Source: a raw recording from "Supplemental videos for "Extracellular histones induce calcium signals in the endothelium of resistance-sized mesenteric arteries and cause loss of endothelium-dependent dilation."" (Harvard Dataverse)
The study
The authors examine how extracellular histone proteins affect Ca2+ in the endothelium of small mesenteric arteries, and endothelial function. The set has four mouse recordings (histones or the TRPV4 channel agonist GSK1016790A, each with or without prior depletion of intracellular Ca2+ stores by cyclopiazonic acid) and one human artery exposed to histones. No untreated control was deposited.

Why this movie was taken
It is the mouse recording with 10 µg/ml histones and no store depletion. A live third-order mesenteric artery from a Cx40-GCaMP-GR mouse was opened flat and its endothelium viewed en face, in a single panel. Green is GCaMP, brighter when intracellular Ca2+ rises; red is Ca2+-insensitive mCherry; yellow is overlap. There are 189 frames, about 0.64 s apart, over about 120 s. Time zero is the start of the clock; when histones were added is unknown. Scale unknown. The authors averaged 10 consecutive 30 ms exposures per frame, adjusted intensities and compressed the video; here pairs of frames were averaged, so very brief events may be blurred, and brightness cannot be compared between movies. It is a chosen representative recording.

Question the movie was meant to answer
In the presence of histones, does endothelial Ca2+ change over two minutes, and if so in which cells, where within them, and with what timing?

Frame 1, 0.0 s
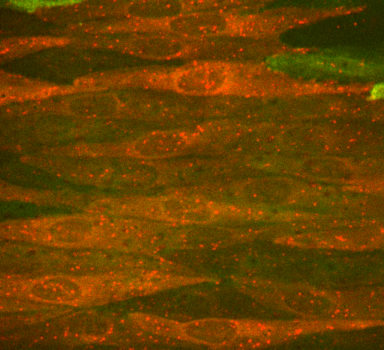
This is the inner lining of a small resistance artery: a single sheet of long, spindle-shaped endothelial cells packed side by side, their long axes parallel, as endothelium normally lies along the direction of flow. In such arteries, brief local Ca2+ rises come from IP3-receptor release from the endoplasmic reticulum or from entry through channels such as TRPV4. They activate K+ channels and nitric oxide synthase, which relax the underlying smooth muscle. Extracellular histones, released by damaged cells and neutrophils, are strongly basic proteins that could disturb this signalling by opening channels or permeabilising membrane; this recording tests whether and where Ca2+ changes in their presence.

At the start, most cells hold low cytosolic Ca2+: mCherry outweighs GCaMP, and the nuclei stand out as dimmer ovals. Cells differ in mCherry, so sensor expression is probably uneven, and the dark cells may simply carry little sensor. The mCherry puncta are probably reporter protein accumulated in lysosomes, not Ca2+ events. A few cells differ: one tapered cell on the upper right and two partly visible at the edges have strong GCaMP relative to mCherry, suggesting Ca2+ is already raised there. Without a pre-histone baseline, I cannot say histones caused this.

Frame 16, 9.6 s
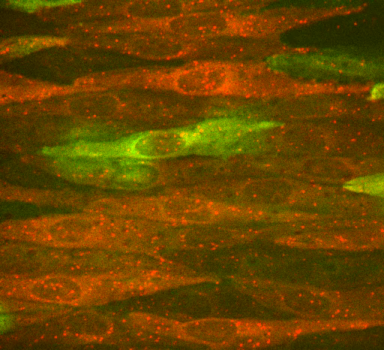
Individual endothelial cells are now firing large Ca2+ waves while most of the sheet stays quiet. In the central spindle cell, GCaMP first rises at a small spot in one arm at about 5 s, and a second site in the opposite arm follows at about 6.4 s. The second spreads quickly through its arm, and by 9.6 s signal fills the cytoplasm around a still dimmer nucleus. Such spread suggests regenerative IP3-receptor release, with Ca2+ recruiting neighbouring receptors, but does not prove it: in the companion store-depleted recording, rises in histones also start at a spot and widen through the cell. In other work, histone-evoked Ca2+ events in this endothelium need extracellular Ca2+ (PMC12338662), so entry through channels or disturbed membrane could supply the trigger or more.

The adjoining cell below follows, from a spot beside its nucleus that faces the active cell. Ca2+ or IP3 may have crossed gap junctions, although waves evoked by IP3 in intact artery endothelium can pass between cells by other means (PMC12243451), and independent firing is possible. Cells at the tissue margins in view fire separately: one rises by 1.3 s, peaks near 3–5 s and is already falling, so it can still clear Ca2+. The three initially bright cells stay high, unlike this transient.

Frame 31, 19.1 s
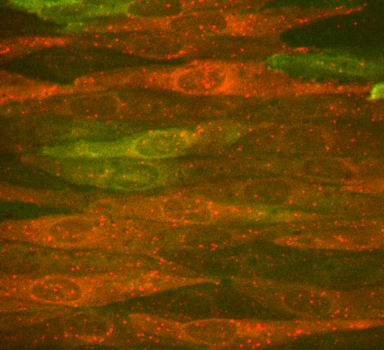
The waves now pass through nuclei, run along the adjoining cell, reach two more cells and begin to be cleared. By 11.5 s the central cell's nuclear region has brightened to near its surroundings, probably as Ca2+ diffuses in through nuclear pores. Its arm away from the neighbour's starting zone dims first, then partly brightens again by 14 s, suggesting renewed release or redistribution within the cell.

In the adjoining cell, GCaMP advances lengthwise past the nucleus between 9.6 and 14 s. That moving front favours the cell's own regenerative release, whether or not a neighbour's signal started it. A cell above the central arm rises weakly from about 10 s, and a strip below the adjoining cell from about 12 s, so the activity spreads to bordering cells on both sides and then stops. The central pair fades, unevenly, more slowly than it rose, as expected if SERCA and plasma-membrane pumps remove Ca2+.

Three marginal cells also recover, while the upper-right cell stays high. Signal newly extends inward at the upper left by 17.9 s, and a small patch brightens in another cell's arm by 19.1 s, so activity remains asynchronous.

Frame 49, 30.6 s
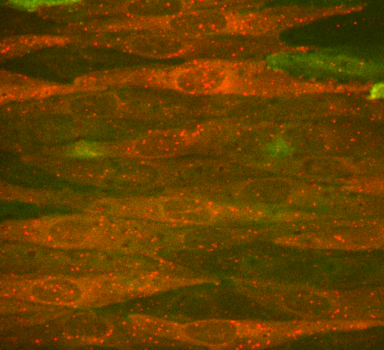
The central pair of cells has now largely cleared its Ca2+, while a neighbouring cell fires a more confined event. The perinuclear cytoplasm of the central cell dims by 21–23 s, and the adjoining cell returns to near its starting level. One arm of the central cell, however, keeps a compact GCaMP hotspot that stays in place through 30.6 s. Because the rest of the cell recovers, this suggests continued local release or entry there, though slower local removal is possible.

Farther along the sheet, Ca2+ rises beside another cell's nucleus by 21.1 s, spreads across the nuclear region by 23.0 s and is nearly gone by 28.7 s, without filling the cell. Regeneration probably failed beyond that zone. A fresh focus nearby at 30.6 s suggests a second release site, perhaps in the same cell. Dim cytoplasm separates these events from the central cell, so no intercellular wave is visible.

The inward extension at the upper left recedes, while the upper-right cell remains high.

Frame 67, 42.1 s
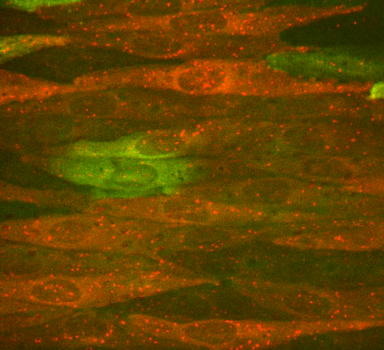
The pair of cells that fired together earlier now fires again, this time apparently in the opposite order. In the adjoining cell, a small focus beside the nucleus, where its first wave also appeared, rises by 32.6 s and fades to a faint remnant by 38.3 s. Then the whole perinuclear region ignites by 40.2 s, and GCaMP spreads along both arms by 42.1 s. The first puff probably stayed below the threshold for regenerative release; the second exceeded it. Renewed firing about 30 s after its last wave suggests its release machinery and stores had recovered.

The central cell brightens by 40.2 s along the border facing this neighbour, then fills toward its hotspot. That hotspot, where its first rise began, had persisted for about half a minute without launching another wave, so it is not the obvious trigger. The starting place strengthens the case for a signal passing between the cells, perhaps Ca2+ or IP3 through gap junctions, though a shared stimulus remains possible. A strip below also rises, perhaps a third cell.

Elsewhere, the confined focus fades, and a marginal cell at the upper left fires by 38.3 s, then begins dimming.

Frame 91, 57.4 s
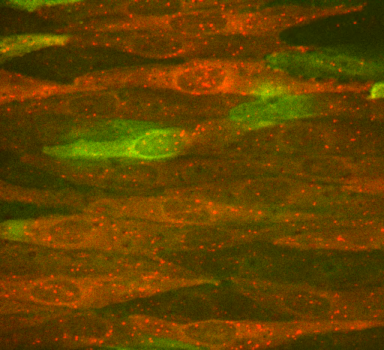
The central cell now fires a third wave, from beside its nucleus and with a different partner. Its last wave and its lower neighbour's clear together by about 47 s, faster than the first pair of waves, perhaps because less Ca2+ was released, so removal still works. GCaMP then rises faintly beside the central nucleus at 55.5 s, surges there by 56.2 s, and only afterwards runs out along the arm, filling it by 57.4 s as it rings and enters the nucleus. A faint focus lingers at the old hotspot partway along that arm, well away from this start, so it is not the trigger. The cell's previous wave also began beside the nucleus, which suggests a sensitive release site there.

The cell above follows along the shared border from 56.2 s, while the lower neighbour is still near baseline. Farther along the sheet, another cell and a patch in the bordering mCherry-rich cell rise together at 55.5 s. This near-coincidence could be chance, as quiet cytoplasm separates the groups.

The upper-left marginal cell refires at about 46.6 and 52.3 s, so recovery there can take only 6–8 s; after the second it stays raised instead of clearing. At the left margin, a sharply bounded rise begun by 44.7 s outlasts the waves without advancing, and is fading.

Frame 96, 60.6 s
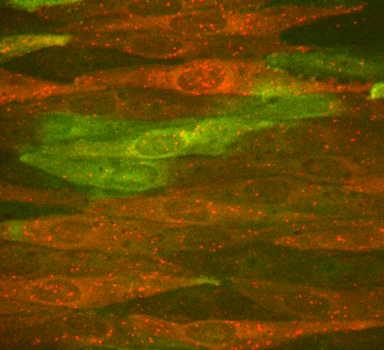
The central cell's wave now crosses into its second arm, and its lower neighbour fires 2–3 s after it. In the central cell, GCaMP moves past the nucleus between 57.4 and 58.7 s, then the first arm dims while the second stays high, so clearance begins behind the front. The upper partner fills away from where it first brightened.

The lower neighbour brightens by 58.7 s beside the central cell's already active arm, then its own front runs to and across the nuclear region by 60.6 s. This order supports a signal crossing from the central cell, perhaps Ca2+ or IP3 through gap junctions, that triggers regenerative release in its neighbour, though a shared stimulus remains possible. It fires about 18 s after its previous wave, so recovery can be shorter than the earlier 30 s interval.

The farther cell's signal also spreads along its length, and the two active groups now touch; they began separately, so neither clearly drove the other. A slender tip of a lower cell brightens locally.

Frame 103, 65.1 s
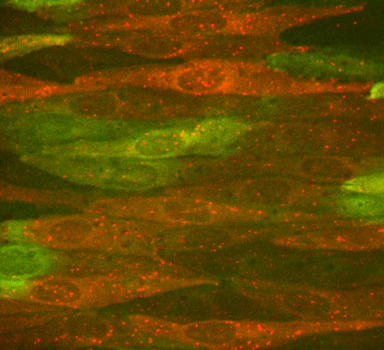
The central group now passes its peak and clears Ca2+ while new groups ignite at the edges. The upper partner's wave runs away from the central nucleus to the left margin by 62.6 s, then fades. The lower neighbour's front crosses its nucleus into the opposite arm by about 62 s, then dims throughout; the central cell's second arm stays highest. The farther cell loses more than half of its signal by 65.1 s, and the patch beside it nearly all, so removal still works.

At the lower left margin, a sliver along the border between two cells brightens first, at 61.3 s, probably in the lower, mCherry-rich cell. The marginal cell above it ignites by 61.9 s, but its front hardly advances past the nucleus between 63 and 65 s, perhaps because regeneration is weaker there. Meanwhile the mCherry-rich cell's marginal end keeps filling. On the other side, the persistent patch in the next mCherry-rich cell strengthens but stays confined.

At the right margin, a tapered cell rises by 62.6 s and the cell beneath it mainly by 64.5 s. This lag fits spread from one to the other, but both waves may have started out of view. Quiet cells separate these groups, arguing against one sheet-wide wave.

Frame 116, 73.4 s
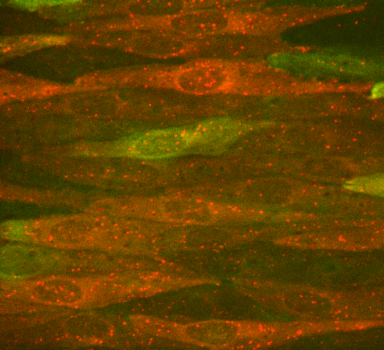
The lower-left marginal cell completes its wave, then begins clearing Ca2+. After stalling just past the nucleus, its front sets off again: by 66.4 s it has run well into the arm, and by 67.7 s it nears the tapered tip. This renewed advance fits regenerative release. The cell dims from 68.9 s, with its arm nearly clear by 73.4 s.

The cells flanking it surge as the front restarts. The lower one, already active at the margin for several seconds, peaks along the shared border at about 66 s, and the upper one spreads from its patch along the border toward its nucleus. Both rise with the front or slightly before it, so they may have helped it onward rather than simply received its signal; exchange in either direction would fit, as would a shared stimulus. Neither signal fills its cell, so regeneration probably failed there. The upper flanking cell keeps a compact patch at its end, suggesting continued local release or entry.

In the central cell, Ca2+ retreats along the first arm toward the nucleus, while the perinuclear region and second arm stay raised after both partners have recovered. At the right margin, the lower cell largely clears by about 70 s but its tapered neighbour stays high. Cells that fire together therefore recover separately, each apparently setting its own balance of release, entry and removal.

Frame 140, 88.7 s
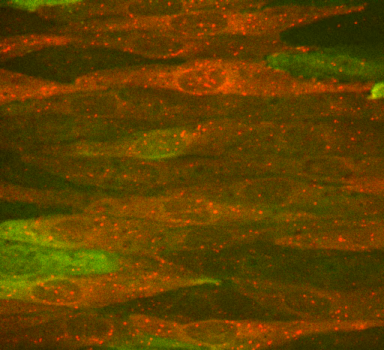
After about 12 s in which release is outweighed by removal, the lower-left marginal cell fires again. Until 86.2 s no new large wave is visible, only a small focus flickering over a bottom cell's nucleus from about 79 s. The right-margin tapered cell is nearly clear by 76.0 s, and the upper-left marginal tip, raised since about 52 s, by 79 s, so both were slow recoveries. The central cell's second arm fades by about 81 s. Its perinuclear signal declines more slowly, perhaps because Ca2+ leaves the nucleus slowly or low-level release continues.

GCaMP surges in the marginal cell by 86.8 s, about 25 s after its last wave began and before its nuclear region had fully cleared. The front runs along the arm, still sharp at 88.7 s. The lower flanking cell begins to rise in the same step and the upper follows by 87.4 s, spreading beyond its persistent patch toward the nucleus. This order fits a signal passing outward from the marginal cell, though all three reach the tissue margin and the trigger may lie out of view. The lower cell's far tip also brightens again, with quiet cytoplasm between, suggesting a recurrent release site. A strip at the bottom margin rises separately. The upper-right cell stays raised.

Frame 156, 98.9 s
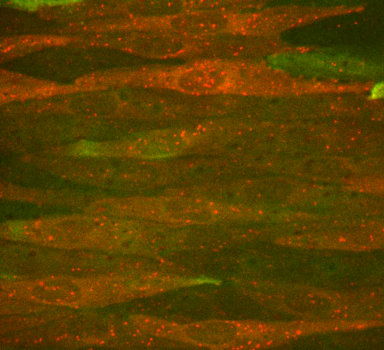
The lower-left marginal cell's second wave fails partway along its arm. Its sharp front advances no farther after 88.7 s; GCaMP falls steeply by 90.6 s and is near baseline by 93.8 s. Unlike the first wave, which crept and then reached the tip, this one never restarts. Release probably fell below what IP3-receptor regeneration needs, perhaps because stores or receptors had only partly recovered or IP3 was lower.

Its upper neighbour retreats to the same compact patch, which outlasts this second wave too, as expected of a fixed site of continued release or entry. The lower neighbour keeps only a sliver at the shared border, while its far tip stays raised and strengthens from about 97 s.

In the central cell, a focus grows in the first arm from 93.8 s, probably near the old hotspot, but launches no wave by 98.9 s. A bottom cell shows a small patch over its nucleus at 97.0 s that is gone by 98.9 s. The sheet is now dominated by confined events, although the upper-right cell stays high.

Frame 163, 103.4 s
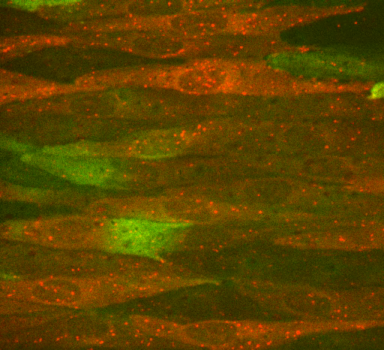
Two cells now launch large regenerative waves almost together, ending the lull of confined events. In the mCherry-poor cell at the left margin and in the marginal tip of the central cell's lower neighbour, GCaMP rises together at 100.9 s. The neighbour's tip is strong by 101.5 s, and its front runs inward through 103.4 s, while the mCherry-poor cell, which carries little sensor, stays faint. Neither clearly leads, so the trigger may lie in either cell or out of view. The central cell's arm brightens along the border from 102.1 s and fills by 103.4 s, after its own focus had faded without a wave; this later start fits a signal passing from the neighbour.

The upper flanking cell, which twice responded only partially, now fires strongly. Ca2+ starts at its tapered end by 102.1 s and sweeps lengthwise, the front still sharp at 103.4 s. It starts opposite the persistent patch, so that patch is not the obvious trigger. Quiet cytoplasm separates the two waves, so independent initiation is likelier than spread between them. The lower cell's tip meanwhile fades.

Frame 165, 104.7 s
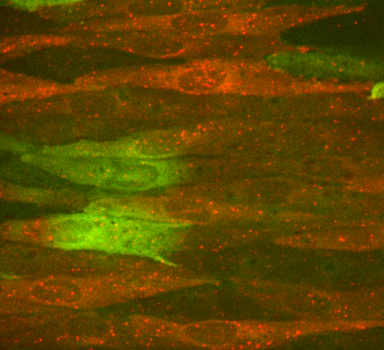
Both regenerative waves now cross the nuclear regions of their cells, running in opposite directions, and each engages a neighbour. In the upper flanking cell, the front covers at least as much cytoplasm between 104.0 and 104.7 s as in the step before. Passive diffusion from one source would slow with distance, so this favours relayed release along the cell, probably through IP3 receptors, although relayed entry cannot be excluded. The end with the persistent patch is still just ahead of the front, confirming that the wave began elsewhere.

The cell above it brightens at 104.0 s alongside the active region, then toward its rounded end by 104.7 s. That order fits a signal crossing the shared border, perhaps Ca2+ or IP3 through gap junctions.

In the central cell's lower neighbour, GCaMP outlines the nucleus by 104.0 s and passes it by 104.7 s, as signal also rises inside. The central cell's own front follows slightly behind, reaching its nuclear edge. Such close tracking suggests continued exchange along their border, though parallel independent waves remain possible.

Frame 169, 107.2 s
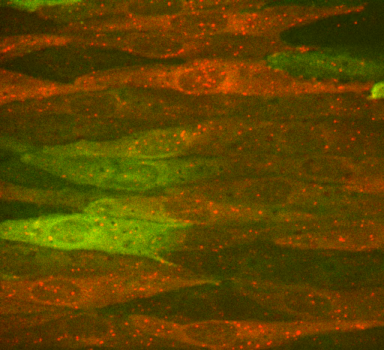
The strongest wave, in the upper flanking cell, now completes its run and starts to be cleared. Its front crosses the end with the persistent patch and reaches the far tip by 106.0 s; GCaMP then falls throughout, and the thin tip where the wave began also fades. The nuclear region brightens nearly as much as the cytoplasm around it once its smaller share of sensor, seen in mCherry too, is allowed for, so Ca2+ has entered the nucleus by the time the front has passed.

Its partners respond only in part. The cell above peaks at its rounded end at about 105.3 s, but the signal fades without filling its length. The cell below shows a faint rise along the border at 106.0 s, already weaker by 107.2 s, though glow from the bright cell may contribute. A signal probably crossed without starting full regeneration.

The central cell's lower neighbour carries its front beyond the nucleus, but the front slows and weakens from about 106.0 s. Both cells of that pair dim together. Higher in the sheet, a small focus beside another cell's nucleus peaks at 105.3 s and fades without launching a wave.

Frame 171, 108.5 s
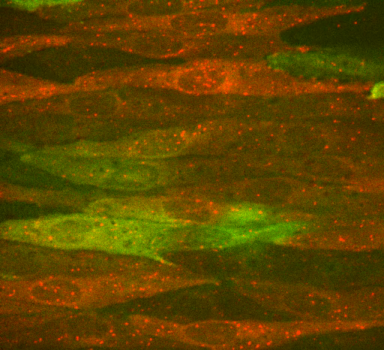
A fresh wave ignites in the cell lying end to end with the upper flanking cell, just as that cell clears its own Ca2+. At 107.9 s, GCaMP rises on the far side of the new cell's nucleus, with dim cytoplasm separating it from the clearing cell. By 108.5 s, the signal runs both ways, around the nucleus and toward the tapered tip. Such rapid, strengthening spread suggests regenerative release. A remote start argues against a Ca2+ front simply crossing the end junction; IP3, which GCaMP cannot report, could have crossed and reached a more sensitive site, or the cell fired independently.

Two neighbours rise alongside the new focus by 108.5 s. The cell above, whose rounded end responded earlier, now releases locally in its other arm. Its nuclear region between them remains dim, so this looks like a second release triggered beside the new wave, rather than the first response advancing. The tip of an mCherry-rich cell lights on the opposite side. The mCherry-poor cell below rises only faintly at the border, where glow may contribute. The earlier central pair keeps dimming.

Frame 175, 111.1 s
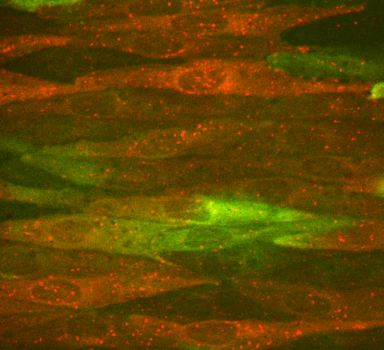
The upper cell's confined release now tips into a much larger one. From 108.5 to 110.4 s, GCaMP in its arm widens only modestly, then by 111.1 s it surges up to the still dim nuclear region and toward the tapered tip. A slow build-up followed by an abrupt rise suggests Ca2+ or IP3 accumulated until the threshold for regenerative release was crossed.

The cell beneath completes its wave, Ca2+ passing beyond the nucleus by 109.1 s and toward the far tip by about 110 s, before beginning to clear. Beside that arm, the tip of the mCherry-rich cell stays bright and its signal lengthens slightly without spreading through the cell, as a signal from the neighbour without full regeneration would predict.

The upper flanking cell keeps clearing. The earlier pair dims around its nuclei first, holding Ca2+ longer toward the left margin, where a nearby strip also rises. A new signal enters at the right margin by 111.1 s.

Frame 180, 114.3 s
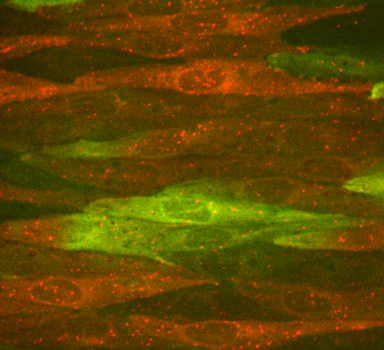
The upper cell's release now completes a full regenerative wave, and the upper flanking cell beneath it fires again. In the upper cell, GCaMP surrounds the nucleus and rises within it by 112.3 s, then the front reaches the rounded end by 114.3 s. That end rises again only about 9 s after its strong but confined response near 105 s, and less brightly this time, perhaps because its stores have only partly refilled.

The upper flanking cell strengthens from 112.3 s, and its front runs to the edge of its nuclear region, brightest at the leading edge, as renewed release predicts. This comes roughly 10 s after its last wave began, before that wave had fully cleared. The two active neighbours, which fired first, may have passed it Ca2+ or IP3. A strip above also brightens, perhaps another coupled cell.

Apparently in the central cell, one arm rises from 111.7 s but stays confined while its lower neighbour clears. The right-margin signal fills a tapered tip, whereas the mCherry-rich tip still fails to spread.

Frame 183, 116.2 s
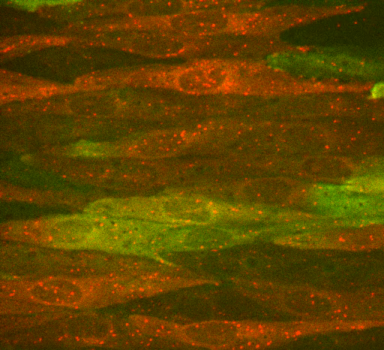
The central group now moves from release to removal while a new wave enters from the right margin. The upper cell loses GCaMP along its whole length by 116.2 s, including around its nucleus, so its pumps clear Ca2+ within seconds of a full wave. The upper flanking cell's front passes the nucleus by 115.5 s but weakens and stops short of the far end. This second wave came only about 10 s after the last, so stores or IP3 receptors may have recovered only partly.

At the margin, both neighbours of the active tapered tip begin to brighten at 114.9 s. The lower one then ignites, its front running inward through 116.2 s as the tip itself starts to dim. This order fits Ca2+ or IP3 crossing gap junctions, though the lower wave may have started out of view.

The central cell's arm shrinks to a compact patch, and the mCherry-rich tip fades. Higher in the sheet, a perinuclear focus peaks at 115.5 s and collapses, probably the same site as at 105.3 s, again below the threshold for a wave.

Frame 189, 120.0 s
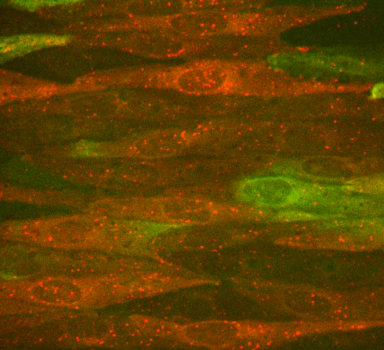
The marginal right-hand cell carries its wave around its nucleus as the recording ends. Its front nearly stalls at the nuclear edge around 117.4–118.1 s, then accelerates along both nuclear sides and encircles it by 120.0 s, GCaMP rising inside as well. Speeding up with distance favours renewed IP3-receptor release over diffusion alone. Bordering cytoplasm above and a strip below brighten from 119.4 s, consistent with gap-junction passage, though glow may contribute. A distant upper-left marginal cell ignites by 118.1 s and fills its visible tip, probably independently.

The upper cell clears while the upper flanking cell keeps a shrinking wedge, probably at the end where its recent waves began. The compact patch in the central cell's arm persists.

Over two minutes in histones, then, endothelial Ca2+ changes as repeated, asynchronous waves and confined events in individual cells or small groups. Most cells that fired recovered, unlike the upper-right cell. Without a baseline or control, histones cannot be named the cause.

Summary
The endothelium of this artery behaves as a sheet of excitable cells that are only loosely coupled. Local Ca2+ rises either stay confined or trigger waves along a cell, probably by regenerative release through IP3 receptors, and pumps then restore low Ca2+. At 0.0 s most cells are quiet, but three have steadily strong GCaMP. The central cell and its lower neighbour fire from about 5 s and largely clear by 23 s, except for a hotspot in one arm that lasts until the second firing near 40 s. A third wave at 56–61 s includes an upper partner. An upper-left marginal cell fires at 38.3, 46.6 and 52.3 s, then stays raised until about 78 s. Activity moves to the lower-left margin at 61–73 s, lulls until 86 s, then resumes with a wave that stops partway at 88.7 s. From 101 s, larger groups fire, with neighbours often starting along shared borders (108.5 s). At 120.0 s a wave is encircling a nucleus in the right-hand part of the sheet. Most cells that fire recover, but the upper-right cell stays high throughout.

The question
Partly answered. Endothelial Ca2+ clearly changes during the recording, in individual cells and small groups, never in more than about a fifth of the field at once. Rises begin in arms, tapered ends or beside nuclei. Some remain local; others cross the cytoplasm within a few seconds, enter nuclei and clear over seconds to tens of seconds. Repeats come roughly 6–46 s apart without a shared rhythm. Comparing 0.0, 57.4, 88.7, 108.5 and 120.0 s shows the active cells changing. Without a baseline or untreated control, the movie cannot show that histones caused this. Nor can it separate store release from entry: in the companion recording with depleted stores, rises in histones still start at a spot and widen, so spread alone does not identify IP3 receptors, and other work finds that extracellular Ca2+ is needed (PMC12338662). How signals pass between cells is also open; gap junctions are one candidate, but contact-dependent relay has been reported in artery endothelium (PMC12243451). Vessel function is not shown.

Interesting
1. Fixed foci outlast waves without starting later ones. The upper flanking cell's marginal end is active from 44 to about 100 s, yet its 102 s wave begins at the opposite end. The central cell's hotspot is where its first rise began, but its waves at 40 and 56 s start beside the nucleus. The foci may mark local entry, membrane disturbance or clustered receptors. The dissociation is fairly sure, the mechanism unknown. Test: image the foci during Ca2+ removal, TRPV4 block and IP3-receptor block, with a membrane-impermeant dye.

2. Refiring is often incomplete: the lower-left cell's second wave (88.7 s) covers about four-fifths of the first one's distance, and the upper flanking cell's near 115 s also stops short. Stores or receptors may recover only partly. Moderately sure, from few events. Test: deliver paired IP3 uncaging pulses at varied intervals with an ER Ca2+ sensor.

3. The steadily bright upper-right cell shows no transient and does not visibly engage its neighbours. It may be injured and uncoupled, since high Ca2+ can close gap junctions, or its sensor balance may differ. The persistence is sure, the cause a guess. Test: calibrate GCaMP, add a membrane-impermeant dye and measure dye transfer.

